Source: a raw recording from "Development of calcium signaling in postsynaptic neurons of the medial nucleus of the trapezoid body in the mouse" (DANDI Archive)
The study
The MNTB is an auditory brainstem relay of glycinergic neurons, each driven by a giant glutamatergic synapse, the calyx of Held. The authors imaged calcium in slices from mice aged one day to three weeks, spanning hearing onset (about day 12), while giving transmitter receptor agonists or trains of electrical stimuli.

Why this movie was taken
It is one of many recordings made to compare receptor-linked calcium signalling across ages; it was not selected for what it shows. Here DHPG, an agonist of group I metabotropic glutamate receptors, was applied to a slice from a female mouse at postnatal day 14. Dose and application times are not stored. Widefield GCaMP fluorescence brightens as calcium rises. Left: fluorescence, uncorrected for bleaching. Right: dF/F against the first 40 s, smoothed and roughly bleaching-corrected; black -3.1%, dark grey no change, white +9.4%. Motion is uncorrected: paired light and dark edges suggest movement, and bands or uniform shifts may be optical. Pixels are binned 3x3; 199 frames cover 0 to 595.2 s, about 3 s apart. Scale is not recorded; orientation may be rotated or mirrored. No labels identify individual cells.

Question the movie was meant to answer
Does calcium in MNTB neurons change during a recording with DHPG at this age, and if so where, when and how?

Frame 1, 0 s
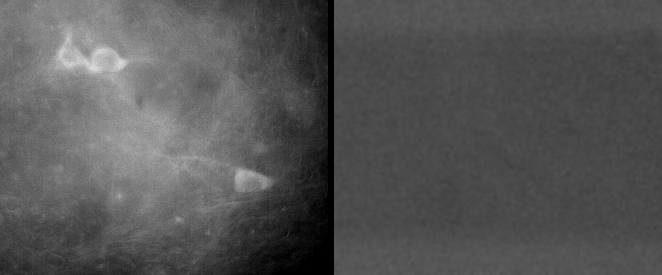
This slice holds a piece of auditory relay two days past the usual onset of hearing. Each principal MNTB neuron is normally driven by one calyx of Held, whose glutamate opens AMPA and NMDA receptors and fires the cell, so that it releases glycine onto its targets. Calcium then enters mainly through voltage-gated channels and NMDA receptors, and pumps and exchangers clear it. DHPG tests a slower route. Group I metabotropic receptors (mGluR1/5) typically act through Gq and phospholipase C to make IP3, which releases calcium from the endoplasmic reticulum, and they can also open cation channels or raise excitability. The question is whether neurons of this age still use that route.

Three somata stand out in GCaMP: two close neighbours, and a solitary one tapering into a process. The rounder neighbour has a bright rim around a dimmer centre, probably cytoplasm around a nucleus that holds less indicator. They are probably principal neurons, though nothing labels them as such. Hazy fluorescence and fine fibres around them suggest out-of-focus cells and neurites. Their brightness reflects indicator content as well as calcium, so it does not show that they are active. The dF/F map is nearly flat, with no cell-shaped signal, consistent with calcium at its resting level.

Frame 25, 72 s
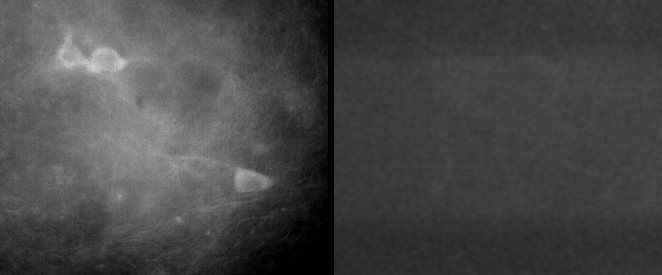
The three somata hold their calcium near rest through the first 72 s. None of them brightens or darkens as a cell in the dF/F map, and their GCaMP outlines stay the same. The neurons are therefore not producing large, slow calcium rises on their own, and their clearance is keeping up with any resting entry. Isolated spikes could still be missed, because each may add little calcium and frames are 3 s apart. The horizontal bands that switch between lighter and darker cross cells and background alike, so they are probably optical.

By 60 to 72 s a few very faint, thin streaks appear in the surrounding neuropil. They could be a slight calcium rise in fine neurites or a small shift of the tissue, and they are too weak to call a response. With the application time unknown, this quiet stretch cannot show whether mGluR1/5 is inactive or DHPG has simply not arrived.

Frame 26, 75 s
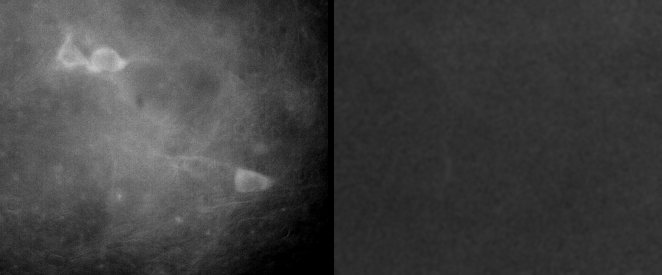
The three neurons still hold calcium at rest, with no sign of store release or calcium entry between 72 and 75 s. None of the somata separates from its surroundings in the dF/F map, and their GCaMP outlines are unchanged. The whole field dims slightly and the horizontal bands fade within one frame, in cells and empty neuropil alike, so this is probably a change in illumination rather than a shared fall in calcium.

One short, faint streak in the neuropil between the paired cells and the solitary one is barely visible at 72 s and a little clearer at 75 s. It could be a thin neurite with slightly raised calcium, but it is close to the noise and a small focus shift could produce it, so it is not yet a response. Whether DHPG has reached the slice remains unknown.

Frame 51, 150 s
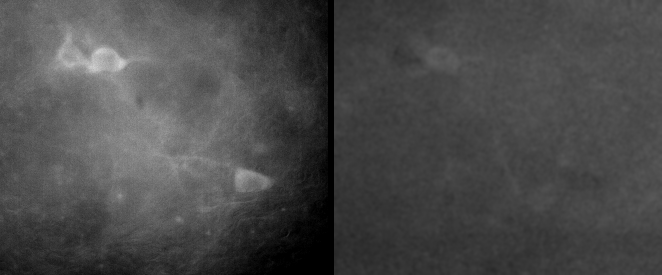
The rounder of the paired neurons probably begins a small, slow calcium rise. Its soma separates from the background in the dF/F map by about 114 s and is slightly clearer at 150 s, when a short process leaving it also faintly brightens. The change is only about 0.5 to 0.8% and builds over tens of seconds, unlike the abrupt, large transient expected from massive store release. Weak mGluR1/5 signalling through IP3 or a cation conductance could produce it, but the DHPG timing is unknown.

Its neighbour darkens from about 99 s, and by 150 s the solitary soma also shows a faint dark patch. A fall in calcium is possible, but the tissue has hardly shifted sideways, so a slow focus change or unequal bleaching is more likely, and either could also contribute to a rise this small. A thin neuropil streak from about 126 s has the same ambiguity. From about 144 s the whole field starts to lighten, with no cell outline. There is no shared rise confined to the three neurons.

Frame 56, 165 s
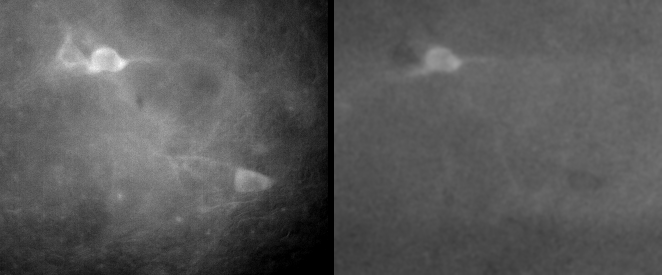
The rounder paired neuron is now clearly raising its calcium. Its slow ramp steepens, climbing in most frames from 153 s, so that by 165 s the soma reaches roughly 3% above its surroundings and is visibly brighter in GCaMP itself. The rise fills the whole soma and extends into a process on each side, one running beneath its neighbour. Because the cell brightens throughout, without a matching dark edge, calcium now explains it better than drift or focus change.

The ramp steepens within seconds of the start of the field-wide lightening. Other DHPG recordings from this study show a similar lightening starting at about 130 to 150 s, even where single cells show no obvious rise. It therefore probably marks a scheduled step such as the drug solution arriving, which favours a DHPG response without proving it. Sustained mGluR1/5 signalling could act through IP3-driven store release. It also depolarizes MNTB neurons and promotes firing in slices [PMC7674593], which would admit calcium through voltage-gated channels. The movie cannot separate these routes.

The adjacent neuron and the solitary one stay slightly dark, so neither shares the rise. They may differ in receptor expression, drug access or health, but focus change and bleaching could mask small responses.

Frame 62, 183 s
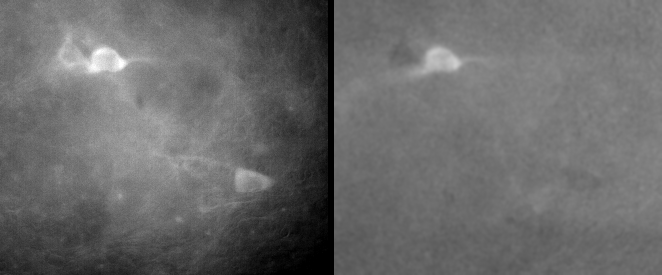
The rounder neuron keeps raising its calcium, though the climb is slowing, and it does not yet recover, so entry or store release still outpaces its pumps and exchangers. Its soma gains most of the new rise by about 171 s and reaches roughly 4% above its surroundings by 183 s. Part of the apparent gain is the continuing field-wide lightening, so the cell's own increase since 165 s is only about 1%. The whole soma is raised, most strongly at the pole giving rise to the thin process, and both processes remain elevated. The one beneath its neighbour can be followed faintly farther from the soma.

Sustained elevation without separate peaks suggests a persistent drive, such as continued mGluR1/5 signalling or tonic depolarization. However, fast spiking would also blur into a smooth signal at this frame rate.

The adjacent neuron and the solitary one remain slightly dark, with no sign of delayed recruitment. A small hazy oval beside the solitary soma has lightened by a few tenths of a percent. The tissue has barely moved, so this may be a weak calcium rise in an out-of-focus cell, although a slight focus change could produce it.

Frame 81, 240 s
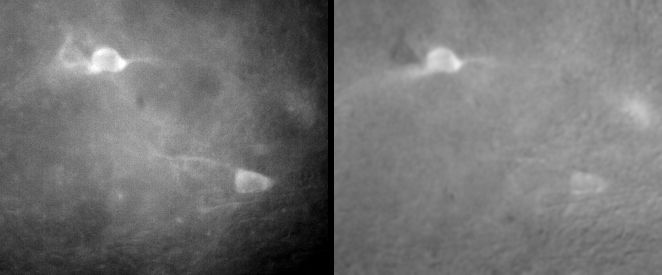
The solitary neuron now joins in, with repeated brief transients rather than a ramp. Its soma, slightly dark until about 210 s, first brightens at 216 s by about 1% and sinks back into its surroundings by 222 s. A larger transient lifts it roughly 3% above them at 231 s, together with its long process. By 240 s the soma has lost up to half of this rise and the process has nearly faded. Thin processes, with more membrane per volume, generally clear calcium faster. Spike bursts opening voltage-gated channels would fit, but so would repeated IP3-driven store release; 3 s sampling cannot separate them.

A hazy patch farther out starts to brighten by about 213 s, peaks near 234 s and is still bright at 240 s, probably an out-of-focus cell or neuropil. The small oval beside the solitary soma was clearest near 198 s and is now fainter. The rounder neuron holds its plateau with both processes raised, and its neighbour stays dark.

This staggered recruitment could reflect DHPG reaching cells with different sensitivity, though spontaneous activity remains possible. The grainy relief at 240 s suggests slight movement, which would not explain a whole cell and its process lighting up.

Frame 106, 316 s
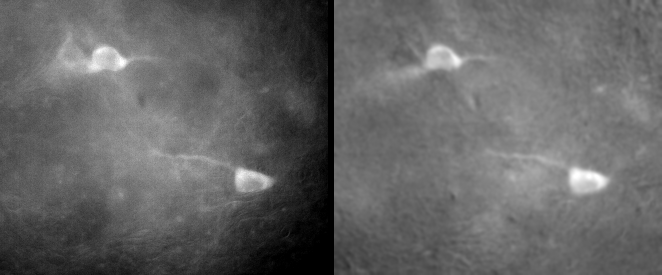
The solitary neuron builds its calcium into a sustained rise, so its early transients were the prelude to a longer response. Further peaks at about 262 and 283 s ride on a climbing baseline, and the level keeps growing to roughly 6% above its surroundings by 316 s. Its long process brightens too and stays continuous with the soma, so the whole cell is engaged. Transients merging into a plateau could mean rhythmic store release giving way to maintained entry, or bursts giving way to tonic firing; 3 s sampling cannot tell.

A second source appears next to it: a diffuse glow beneath its process lights up between 243 and 259 s and then fades slowly, most likely an out-of-focus cell or dendritic tangle gaining calcium. The distant hazy patch stays bright to about 268 s and then falls to about a third of its peak by 301 s, so this source recovers while the two sharp neurons remain raised.

The rounder neuron keeps its plateau, highest around 256 to 265 s and only slightly lower by 316 s. The paired neighbour still does not brighten, and fine streaks there suggest drift.

Several responders fit persistent mGluR1/5 drive. The field-wide signal crests near 253 s and has dimmed by 316 s; it has no cell outline, so its source is uncertain.

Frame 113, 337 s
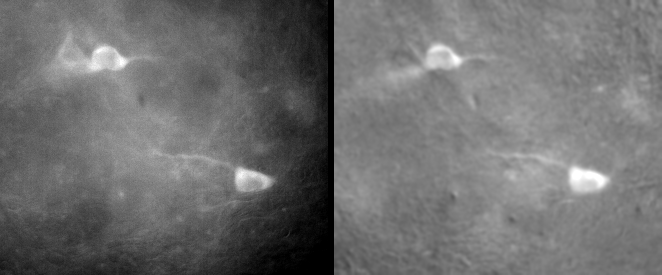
The solitary neuron reaches the top of its response between 316 and 337 s. Its soma peaks at roughly 6.5% above its surroundings at about 325 to 331 s and slips only slightly by 337 s, and its long process stays raised along its visible length. The rounder neuron stays elevated in its soma and both processes, about three minutes after its ramp steepened, but it is sagging slowly, to roughly 4% from its highest level of nearly 5%. Neither shows separate peaks now, so the solitary cell's earlier transients have fused, though oscillations faster than the 3 s sampling would be missed.

An elevation this long is hard to sustain by emptying the endoplasmic reticulum alone, because pumps would export the released calcium. Continued entry is therefore probable, through store-operated channels, an mGluR1/5-linked cation conductance or voltage-gated channels during tonic firing. In cultured cortical neurons, store-operated entry maintains the DHPG response [PMC5735122]. Poor cell health could also hold calcium high, and only recovery would argue against that.

The glow beneath the solitary cell's process continues to fade. The paired neighbour is still not recruited. A diffuse brightening far from the responders comes with a field-wide lightening and has no cell outline, so it is probably optical.

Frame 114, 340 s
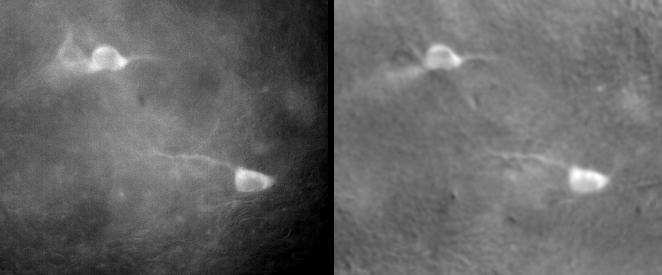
Both responding neurons keep their calcium raised between 337 and 340 s, with no new rise. Their somata and processes dim slightly, mostly along with the background, so 3 s is too short to tell whether clearance has begun. The solitary cell's process remains continuous with its soma, and the paired neighbour is still not recruited.

In the rounder neuron, dF/F is highest along one edge of the soma and at the pole giving rise to the thin process, and lower in the middle. Cytoplasm around a less responsive nucleus could explain this, but the darker band along the opposite edge suggests that a slight shift exaggerates it. The whole soma is still raised, so movement alone does not account for the response.

The short neuropil streak between the responders, earlier considered a possible neurite, now has a dark partner beside it and overlies a small dark structure in the fluorescence, so it is more probably displacement than calcium.

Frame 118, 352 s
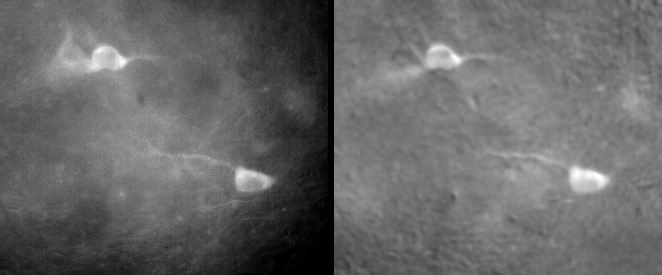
The solitary neuron starts to clear calcium faster than it enters or is released, while the rounder one stays near its slightly lowered plateau. The solitary soma declines gently in almost every frame from 340 to 352 s, losing roughly half a percent of a rise near 6%. It stays the stronger responder, and its long process remains elevated along its visible length. The loss is measured against the neighbouring tissue, so flicker of the whole field does not explain it. The rounder neuron holds its soma and both processes above background, with changes no larger than the frame-to-frame flicker.

A decline this gentle fits a drive that is beginning to wane rather than one that stops.

The paired neighbour is still not recruited: its edges carry adjoining light and dark lines that sharpen slightly, which fits a small tissue shift rather than calcium entering the cell. The neuropil away from the responders only lightens and darkens diffusely, without any cell outline, so this is probably optical.

The long elevation is consistent with mGluR1/5 drive, but without a recorded DHPG time it does not establish it.

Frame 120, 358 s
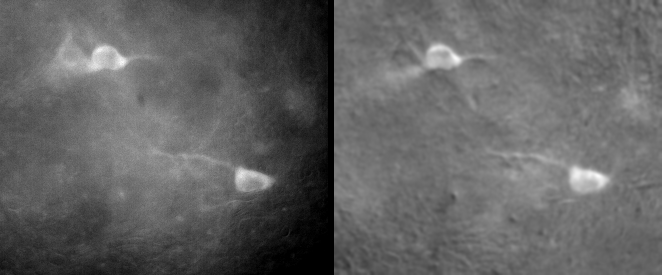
The solitary neuron continues its slow recovery from 352 to 358 s, while the rounder neuron shows no clear change. The solitary soma loses about another half percent relative to its surroundings, to roughly 5%, though it remains the stronger responder and its long process stays continuous with it. The rounder neuron keeps its soma and both processes raised. Both cells and the neuropil dim together at 355 s and the neuropil partly rebounds by 358 s, so that shared step is probably optical; the solitary cell's own loss remains after the rebound.

The rounder neuron's dimmer centre and brighter rim and process pole are unchanged. The paired neighbour is still not recruited.

The hazy patch beyond the solitary neuron is above its surroundings and has been creeping up again since about 304 s, when it had fallen to about a third of its earlier peak. This second rise accompanies the growing tissue drift and has no sharp onset, so a focus change is at least as likely as renewed calcium entry.

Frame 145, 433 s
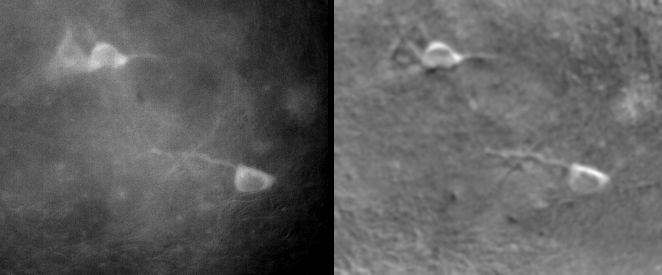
Both responding neurons are now recovering, clearing calcium faster than it enters or is released. The solitary soma has been fading steadily and by 433 s stands roughly 2% above its surroundings, well under half of its peak. The rounder neuron has fallen more slowly, from about 4% to about 2.5%, and its process beneath the neighbour has largely faded. Both losses appear in the GCaMP fluorescence relative to nearby tissue, so they are not just the bleaching correction.

Decline spread over more than a minute, much slower than pumps and exchangers usually need after a brief load, suggests that the drive itself is waning, probably through DHPG washout, receptor desensitization or slowing of tonic firing. It also weakens the earlier concern that failing health held calcium high.

The persistent bright rims may include residual cytoplasmic calcium around the nucleus, but a growing shift exaggerates them, because dark edges now flank the rounder soma and the solitary cell's process. The paired neighbour shows similar edge lines, not recruitment. The distant hazy patch is brighter in dF/F, but it also begins to resolve into a rounded soma in the fluorescence, so a focus change probably explains most of that.

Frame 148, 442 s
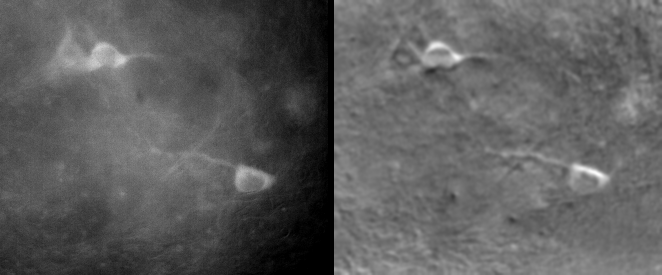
Neither responding neuron changes its calcium measurably between 433 and 442 s, so the recovery under way is too slow to show over 9 s. The solitary soma's interior stays only slightly above its surroundings, and the rounder neuron's centre remains modestly raised. Small dimming from frame to frame is shared with the neuropil and is probably optical. If the drive had stopped abruptly, pumps and exchangers would be expected to lower calcium visibly within such an interval, so the slow course still fits a drive that wanes gradually, by washout, desensitization or slowing firing.

The solitary cell's long process still stands out, but a dark line runs along one side of it and its soma is bright mainly along one edge. Much of that contrast is therefore probably displacement, and it should not be read as calcium persisting in the process after the soma has cleared. The paired neighbour shows only edge lines and is still not recruited.

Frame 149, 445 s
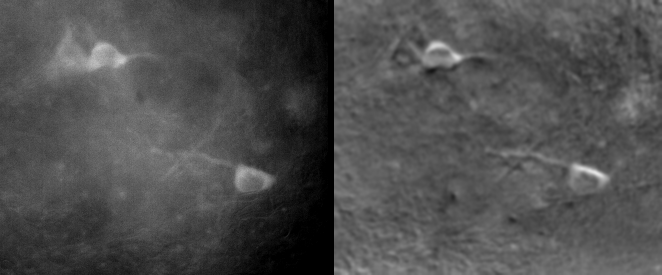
Neither responding neuron measurably changes its calcium between 442 and 445 s, so the slow recovery neither speeds up nor reverses. The rounder neuron's soma and process pole dim slightly, but the empty neuropil beside them dims by a similar amount, so this is probably optical rather than a step of calcium clearance. Relative to its surroundings, each cell still keeps a modest rise of about 2%, and the solitary soma's interior sits somewhat lower than the rounder neuron's.

Fine fibres around the solitary neuron look slightly crisper in the fluorescence, and a thin line with light and dark edges appears beyond its soma. A small focus or tissue shift explains this better than neurites gaining calcium, and it adds to the reasons for not reading the bright rims and process as pure calcium signal. The paired neighbour still shows only edge lines, with no recruitment.

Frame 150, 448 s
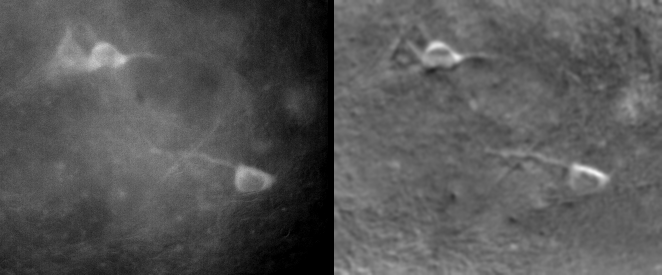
Neither responding neuron measurably changes its calcium between 445 and 448 s, so the slow recovery continues without a visible step. The rounder neuron's interior stays modestly raised and the solitary soma's interior a little less so, with no new transient in either cell. The empty neuropil lightens slightly and without any cell outline, which is probably optical rather than calcium entering many fine neurites at once.

The paired neighbour's edges and a curved fibre between the responders look a little crisper, and the neighbour's interior stays dark between its bright lines. A small focus change explains this better than late recruitment, since calcium entry should fill the soma. The distant hazy patch holds its slight elevation; being a cell whose focus is changing, it could carry residual calcium or merely reflect drift.

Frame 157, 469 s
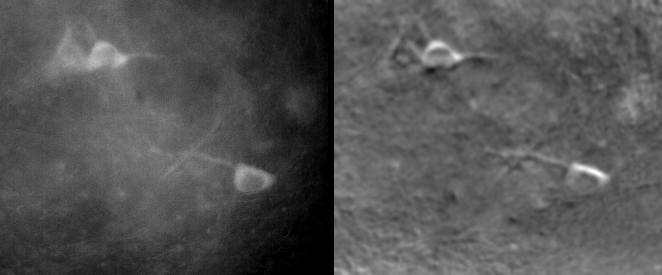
Neither responding neuron shows a new calcium event between 448 and 469 s; both continue their slow recovery. The solitary soma has fallen to about 1.5% above the surrounding neuropil, roughly a quarter of its peak, with its interior lower still, so most of its rise has been cleared. The rounder neuron stays slightly higher, near 2%. A larger residue there could mean that its drive is fading later, or that it clears calcium more slowly, but displacement makes the comparison uncertain.

The solitary soma's bright edge is much stronger than its interior, and its process still carries a dark flank. Renewed calcium entry should raise the whole soma, so this contrast is probably mostly a tissue shift, with sharper focus on the cytoplasm around the nucleus adding to it. Fibres crossing near that process also look crisper in the fluorescence without a matching rise along their length in dF/F, which fits a focus change rather than active neurites. The paired neighbour remains unrecruited.

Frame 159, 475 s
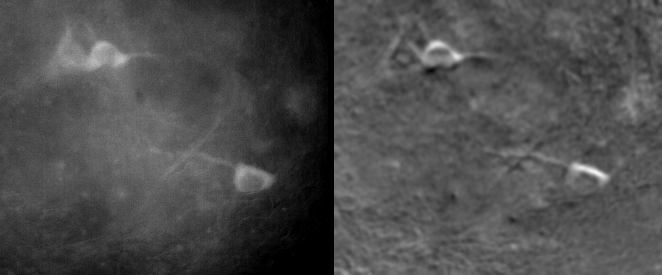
Neither responding neuron measurably changes its calcium between 469 and 475 s. The rounder neuron's interior stays modestly above its surroundings, while the solitary soma's interior stays near the level of the neuropil. Cells and empty neuropil darken together at 472 s and partly rebound by 475 s, so this is probably optical rather than a brief step of clearance and re-entry.

No second transient appears in either cell as the response fades, so these frames give no sign of renewed store release or bursting, although events shorter than the 3 s sampling could be missed. The rounder neuron's residual elevation could reflect a weak remaining drive, but the unchanged light and dark edges on both cells mean that displacement still contributes. The paired neighbour remains unrecruited, and the distant hazy patch holds its slight elevation without a new rise.

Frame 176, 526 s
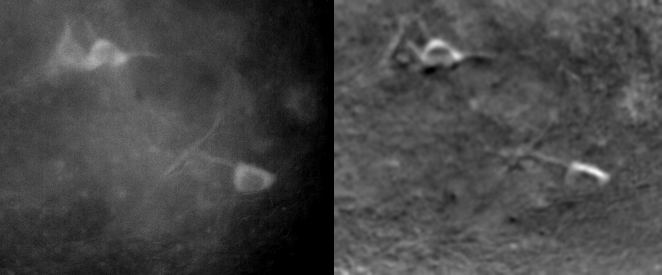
Neither responding neuron starts a new calcium event between 475 and 526 s, and both go on recovering slowly. The solitary soma falls from a little over 1% to about 0.5% above the neuropil, and its interior reaches the neuropil's level, so its sustained rise is essentially over. The rounder neuron loses about a third of what remained and is still about 1% raised. Healthy pumps and exchangers should have cleared a leftover load by now, so this residue probably means either a weak, fading drive or a baseline offset left by focus change and the approximate bleaching correction.

Movement now accounts for more of the remaining contrast. The dark edge beneath the rounder soma persists and looks slightly stronger, and the curved fibre crossing the solitary cell's process sharpens in the fluorescence while gaining a thin light line in dF/F by 526 s. A slow focus change explains this better than calcium entering that fibre alone. The paired neighbour remains unrecruited.

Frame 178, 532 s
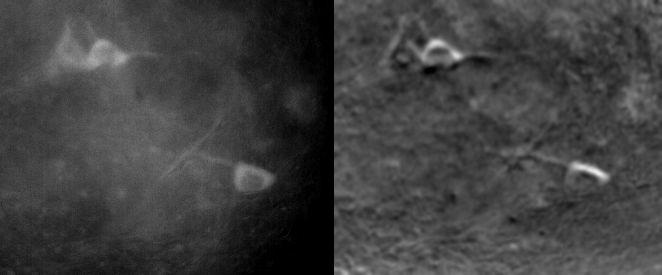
Neither responding neuron measurably changes its calcium between 526 and 532 s, so both remain near the end of their response. The solitary soma's interior stays close to the level of the neuropil, and the rounder neuron's interior keeps its slight elevation. Cells and empty neuropil darken together at 529 s and only partly rebound by 532 s, which is probably optical, since real clearance would be confined to cells that still carried extra calcium.

The rounder neuron's residue and the bright edges of both cells look the same after this dimming as before it, but 6 s is too short to tell a slow clearance from a steady offset, because the tissue shift that shapes those edges is itself slow. A weak remaining calcium entry therefore stays possible. No second transient appears, so these frames give no sign of renewed mGluR1/5 drive or bursting, within the limits of 3 s sampling. The paired neighbour remains unrecruited.

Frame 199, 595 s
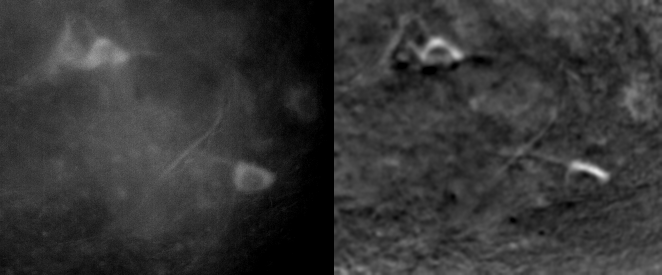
The two responding neurons end the recording with their calcium responses largely over, and neither starts a new event between 532 and 595 s. The solitary soma sinks to the level of the neuropil, while the rounder neuron keeps at most a slight elevation, under about 1%. The dark edges beneath the paired cells deepen and the curved fibre sharpens in GCaMP as the solitary cell's process fades there, while the distant hazy patch now shows the outline of a rounded soma. The tissue and its focus are therefore still moving, and the persistent bright rims are poor evidence of residual calcium.

Overall, two of the three clear somata raised calcium at different times, one by a smooth ramp and one through repeated transients, stayed high for minutes and mostly recovered. At least two hazy sources, probably out-of-focus cells, also lit up; the paired neighbour never clearly joined. The rises follow the field-wide lightening that begins near the same time in other DHPG recordings, so they fit mGluR1/5 signalling remaining functional in some P14 neurons, with a sustained source such as calcium entry. Without a recorded DHPG time, a vehicle control or an antagonist, spontaneous activity remains possible.

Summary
MNTB principal neurons normally receive fast glutamatergic drive from the calyx of Held, while mGluR1/5 can raise calcium more slowly through IP3-driven store release, cation entry or increased excitability. Three neurons stood out at rest and stayed quiet through 75 s. The rounder paired neuron showed a very small rise by about 114 s, steepened from 153 s, and by 183 s was about 4% above its surroundings, with its processes raised. The solitary neuron gave brief transients at 216 and 231 s, then further peaks on a climbing baseline, and reached roughly 6.5% at about 325 to 331 s. Two hazy sources, probably out-of-focus cells, also lit up, one from about 213 s and one between 243 and 259 s. The rounder cell sagged slowly after about 265 s and the solitary one fell from about 340 s; each took one to three minutes to lose half its rise, and both were near background by the end. The long elevation probably needed continued calcium entry. The paired neighbour never clearly responded. Tissue and focus drift grew late, so the bright rims and dark edges at 595 s are poor evidence of residual calcium.

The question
The movie answers it partly. Calcium clearly changed in two of three distinct somata: the 183 s frame shows the rounder neuron raised alone, and 337 s shows both responders raised with their processes. Each rise filled the soma, which drift alone would not explain. The responses were staggered and minutes long, and 448 s shows the interiors fading. The paired neighbour showed no clear rise, although focus change could hide a small one. Attribution to DHPG is favoured but not proven. The field-wide lightening that starts at about 144 s here begins at about 130 to 150 s in other DHPG recordings of the study, so it probably marks a scheduled step such as drug arrival, and the rounder cell's steep rise follows within seconds. Several cells in another recording from the same animal rise in the same window. However, the application time is unknown, there is no antagonist or vehicle control, and the lightening itself may be diffuse calcium or an effect of the solution change.

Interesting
1. The responders differed in waveform: the rounder neuron ramped smoothly, while the solitary one gave separate transients (216, 231, 262 and 283 s) that merged into a plateau. This could reflect rhythmic store release, bursts of firing, or different drug access and receptor density. I am confident of the difference, not its cause. Faster imaging with simultaneous patch recording, with and without TTX, would test it.

2. The neighbour stayed unrecruited although it adjoins a responder, so drug access alone is a less likely explanation. It may lack mGluR1/5, be a different cell type or be unhealthy. Confidence is moderate because focus drift affects this cell. A depolarizing or AMPA challenge would test viability, and post hoc staining would test receptor expression and identity.

3. Both elevations lasted minutes and included processes, which suggests maintained entry rather than one store discharge. In cultured cortical neurons, store-operated entry sustains the DHPG signal [PMC5735122], and in MNTB group I receptors depolarize the cell and promote firing [PMC7674593]. Confidence is moderate. Removing external calcium during the plateau, depleting stores with cyclopiazonic acid beforehand, and blocking voltage-gated or store-operated channels would separate the sources.

